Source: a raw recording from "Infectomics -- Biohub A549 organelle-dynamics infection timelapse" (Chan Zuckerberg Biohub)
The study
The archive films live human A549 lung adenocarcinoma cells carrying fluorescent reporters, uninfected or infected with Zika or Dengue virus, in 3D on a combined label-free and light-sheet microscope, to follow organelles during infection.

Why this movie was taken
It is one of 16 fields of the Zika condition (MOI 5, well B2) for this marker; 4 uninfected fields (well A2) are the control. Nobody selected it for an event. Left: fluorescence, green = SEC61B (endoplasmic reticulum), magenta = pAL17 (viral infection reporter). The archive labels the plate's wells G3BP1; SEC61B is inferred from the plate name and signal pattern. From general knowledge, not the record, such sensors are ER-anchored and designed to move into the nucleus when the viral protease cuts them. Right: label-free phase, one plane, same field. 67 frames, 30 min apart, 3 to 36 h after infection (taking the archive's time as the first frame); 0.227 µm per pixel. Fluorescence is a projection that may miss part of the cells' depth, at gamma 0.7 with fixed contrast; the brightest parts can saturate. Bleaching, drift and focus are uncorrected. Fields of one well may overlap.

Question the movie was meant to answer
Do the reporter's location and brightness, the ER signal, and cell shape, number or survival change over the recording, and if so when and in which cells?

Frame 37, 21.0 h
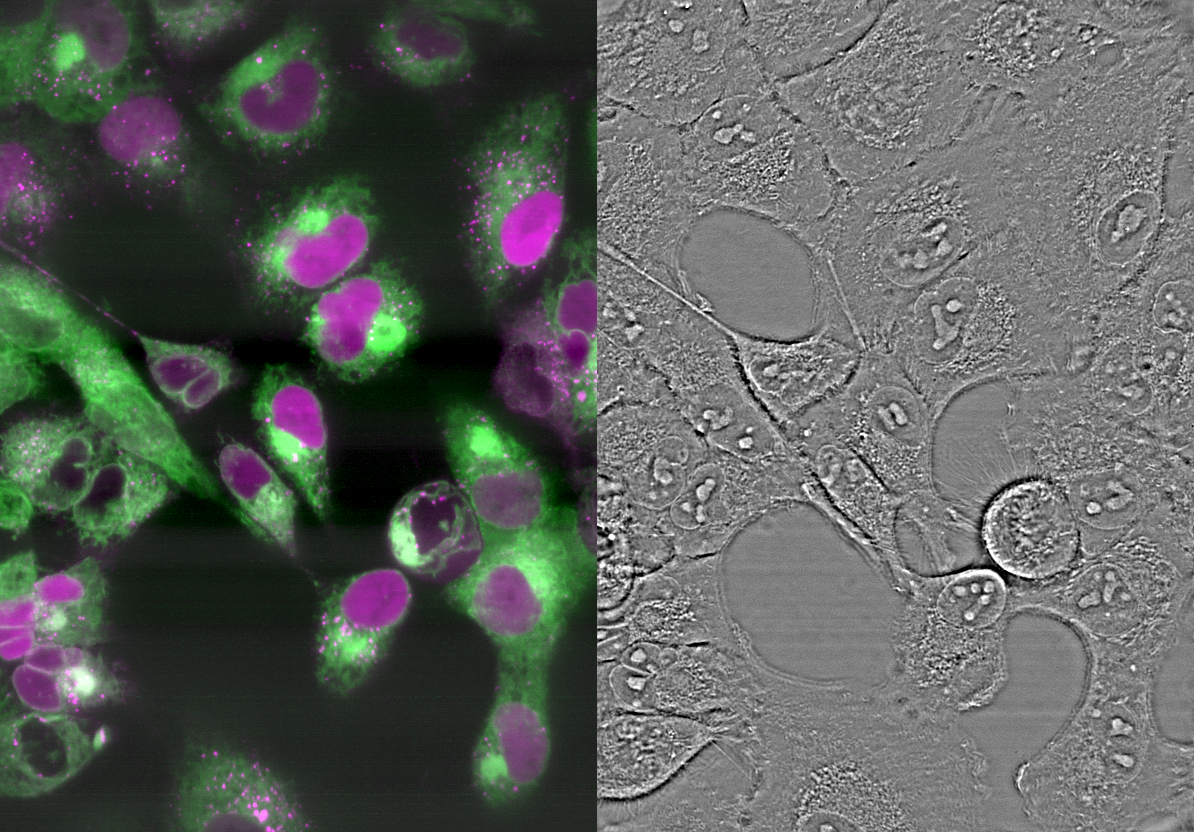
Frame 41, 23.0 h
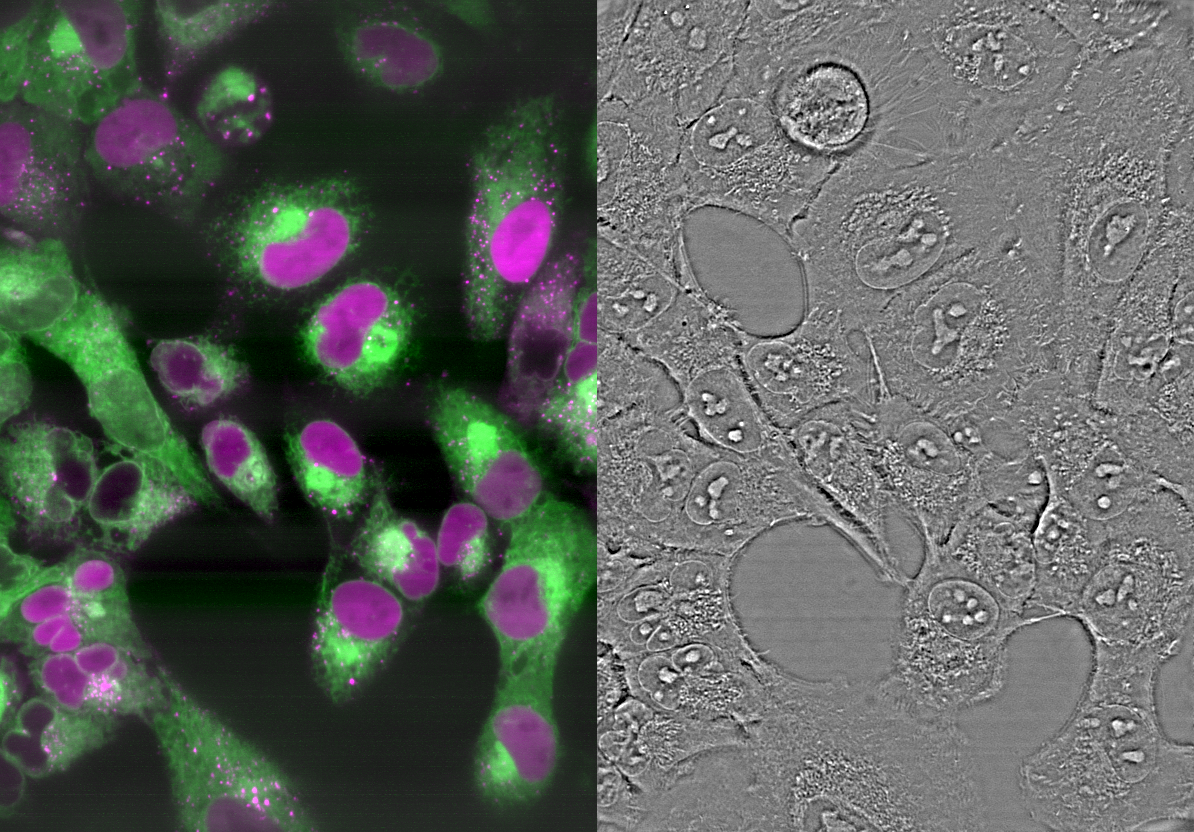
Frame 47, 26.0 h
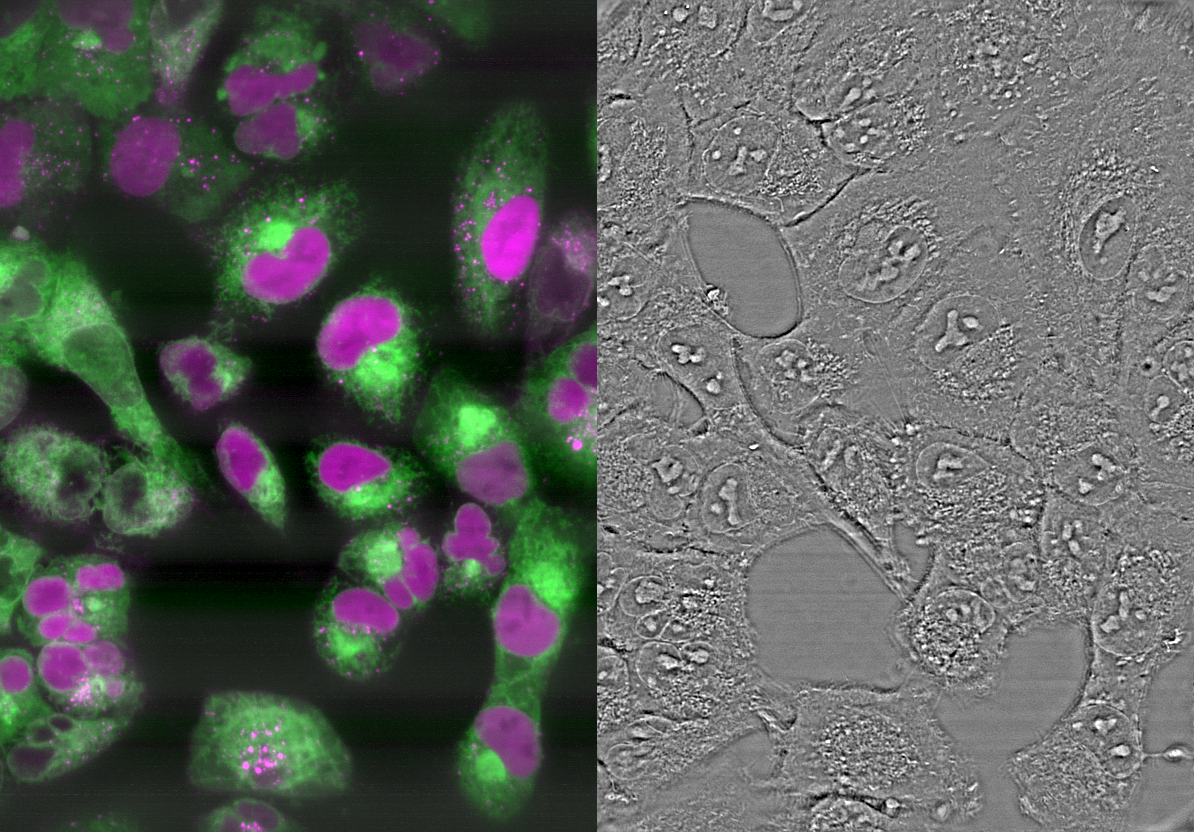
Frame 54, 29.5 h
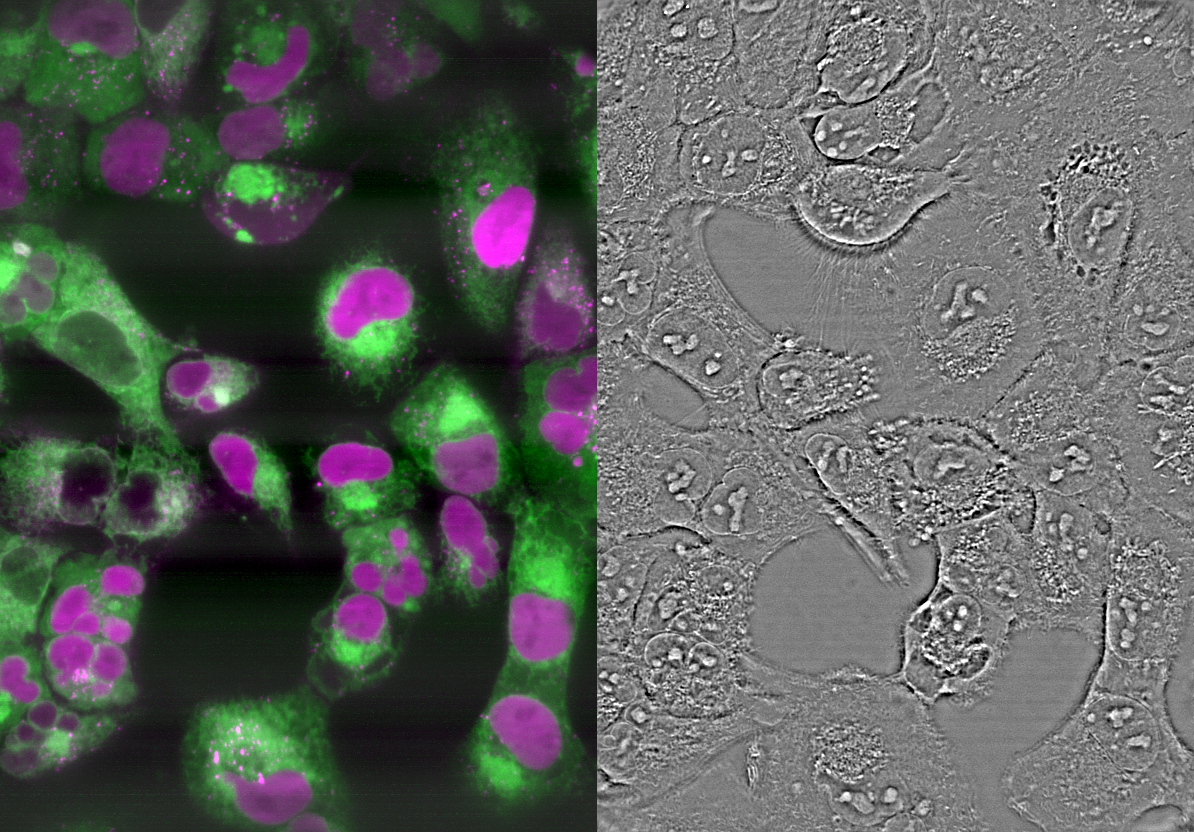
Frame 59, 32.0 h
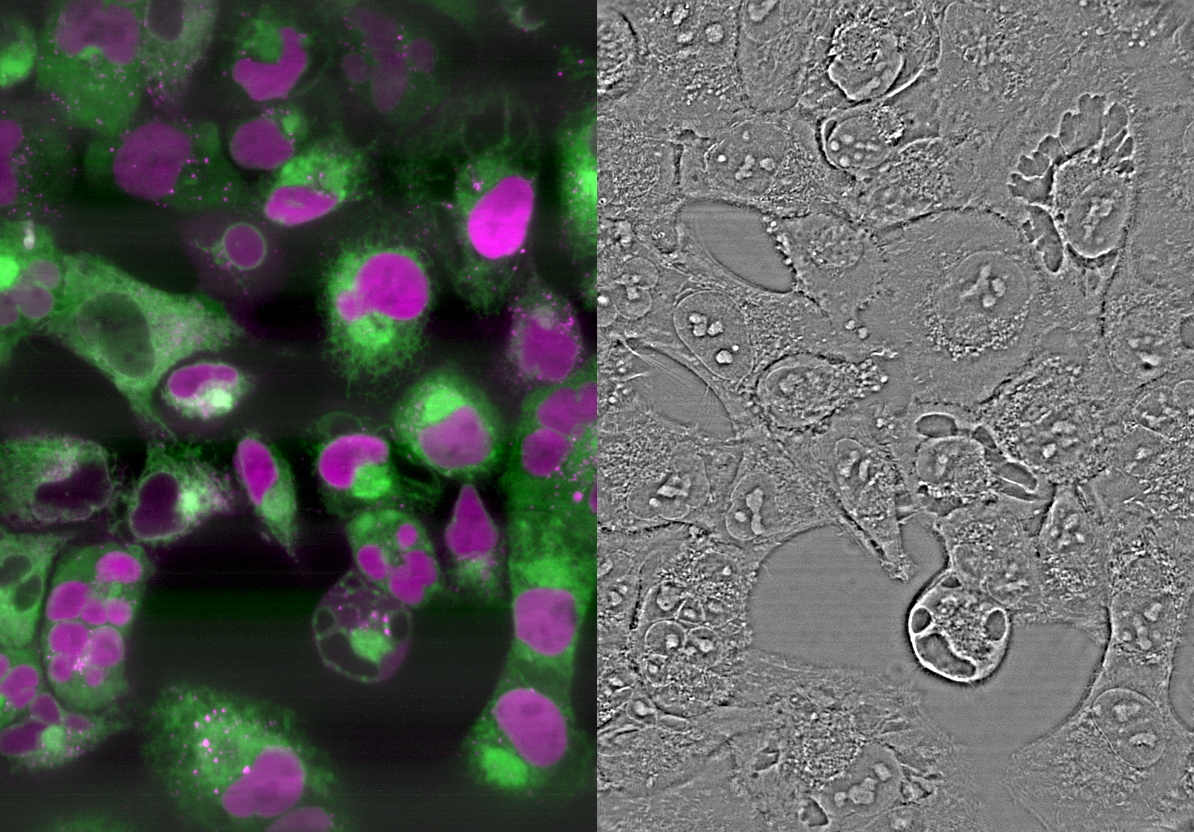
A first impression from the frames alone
The remodelled ER mass survives mitosis as one body and goes mainly to one daughter. Seen: in the cell below the trio, the dense SEC61B mass stays intact beside layered mitotic ER and is pushed to the cortex. One daughter receives most of it. The same bias follows two other divisions and is most extreme at 31 h. Known: ordinary mitotic ER is shared broadly between daughters. Inference: virus-remodelled membrane may resist the mitotic reorganisation that disperses normal ER and be inherited as a single particle, giving sisters different viral loads and fates. SEC61B alone does not prove the mass holds virus.

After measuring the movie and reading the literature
Dense ER clump goes mostly to one daughter
In all six divisions that could be scored in Zika-exposed lung cells carrying a dense clump of endoplasmic reticulum, one daughter received 80-100% of the dense material, though usually a smaller share of the total ER; whether the clump is viral was not tested.

What cannot be tested here comes first: there is no viral stain, no full-depth ER total and no uninfected cell with a comparable mass. What follows is about SEC61B in seven dividing cells of one Zika well.

Late in these fields SEC61B concentrates into a compact body beside the nucleus. In cell A the body stays bright beside layered mitotic ER, is pressed to the cortex and passes mainly to the left daughter. In B the upper daughter keeps it. In C one daughter keeps nearly all, while the other emerges with diffuse reporter and hardly any ER, then carries little more than a nuclear envelope to the end. Four more such divisions appear in three of four other Zika movies.

One daughter holds 80-100% of dense signal in 6 of 6 scorable divisions; in eleven comparison divisions the larger share is 50-77%, so the margin is narrow. Total SEC61B is clearly skewed in 5 of 6 (0.73-0.84); the sixth gave 0.45 with its first outlines and about 0.6 redrawn. Cell size contributes: area share is 0.59-0.71 in those five, and one uninfected division reaches total 0.70 through size.

'One body' holds in part. The mass stayed compact in 4 of 7, loosened or was multiple in 2, and opened into sheets in 1. C's blob lost about half its measured signal after division. Four of six poor sisters kept or rebuilt a small mass.

The best explanation is an ER aggregate that mitosis often fails to disperse, falling passively to one side. Its resemblance to published replication compartments, its absence from the one control movie viewed and nuclear reporter in 5 of 7 cells favour a viral origin. Against this, 2 of 7 showed no reporter. Unequal infection of sisters is weakly supported: a clear reporter difference in 1 of 3 pairs, mild in one, none in one.

Projection could shift the shares, because depth may be missed, but is unlikely to create a difference seen in seven divisions over successive frames. Outlines were unblinded, and fields may overlap.

The record has no paper. The nearest paper opened describes the interphase compartments; another shows that normal daughters receive similar ER unless RTN4 is lost. Aggresomes are known to go to one daughter (abstract). What is left as new is the mitotic fate of these masses: a new case of a known kind. The decisive test is viral RNA and NS3 staining of tracked sisters, with full-depth ER totals.

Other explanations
1. Projection, depth or display artefact. The projection may miss part of the depth, so a sister lying higher could look ER-poor, and fixed contrast can saturate. Against its being the cause: 7 divisions in 4 movies, over consecutive frames and often hours; nuclear envelope and reporter of the poor sister are in view in C; red share is not skewed the same way in other3 and other2 frame 39 (0.45, 0.43). Exact shares, especially totals, could be shifted. 0.07.
2. Unequal cell size. A real contributor: outlines of the richer daughter take 0.59-0.71 of area in five of six, and red share is also 0.60-0.77 in A, B and C. But dense shares exceed area in all six, and ER per outlined area is higher in the mass daughter (1.3-2.5 times); in A it is only 1.3. The size-unequal uninfected division (total 0.70) has dense 0.72. 0.12 as main cause.
3. Mass disperses and re-forms faster in one sister. Fits other2 frames 36-41 and partly A; does not fit B, C, other3. 0.15 as the general rule.
4. SEC61B-overexpression aggregates or stress rather than virus. Against: none in the control movie, including very bright SEC61B cells. For: 2 of 7 cells were reporter-negative. 0.2.
5. Disturbed ER-shaping: RTN4 loss in uninfected HeLa makes ER partitioning unequal. Compatible, untested.
6. Active polarised sorting. No evidence either way.

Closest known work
Nearest opened: PMC10754076 (passages): live imaging of flavivirus concentrating ER into perinuclear main replication compartments. Same kind of mass; the passages returned for mitosis and daughter terms describe no division. Left as new: the fate of such a mass at mitosis, in 7 divisions.
PMC13337110 (passages opened): wild-type HeLa daughters receive similar ER amounts; RTN4 knockout makes this unequal. No virus.
PMC9640912 (passages opened): dengue protease reporter with ER marker in time lapse; inheritance not described in the passages returned.
PMC1750924 (abstract only): cells with aggresomes divide and one daughter receives the aggregate. Closest inheritance pattern; protein inclusion, not remodelled ER.
PMC4555637 (abstract only): yeast ER aggregates retained in the mother. PMC4554919, PMC10320142 (abstracts only): developmental asymmetric ER partitioning in Drosophila. PMC8435300 (abstract only): EM of Zika factories; no division.

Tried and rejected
Total SEC61B share as sole score: rejected, since one size-unequal uninfected division reaches 0.70 and other2 frame 66 gives 0.45 or 0.6 depending on outline. The Mann-Whitney p of 0.003 in a check used a poor outline and, because it took the larger share, counted the wrong sister for that pair; it is not relied on. An apparent pair in other3 frame 45 was dropped as two separately dividing cells. Edge-cut or crowded pairs (main 22, 31, 32; other4 49; other5 48) were not scored. Different sister fates were not established. Not run: the other three control movies, blinded scoring, overlap test. No search found flavivirus ER inheritance at mitosis; the search matches titles and abstracts only.

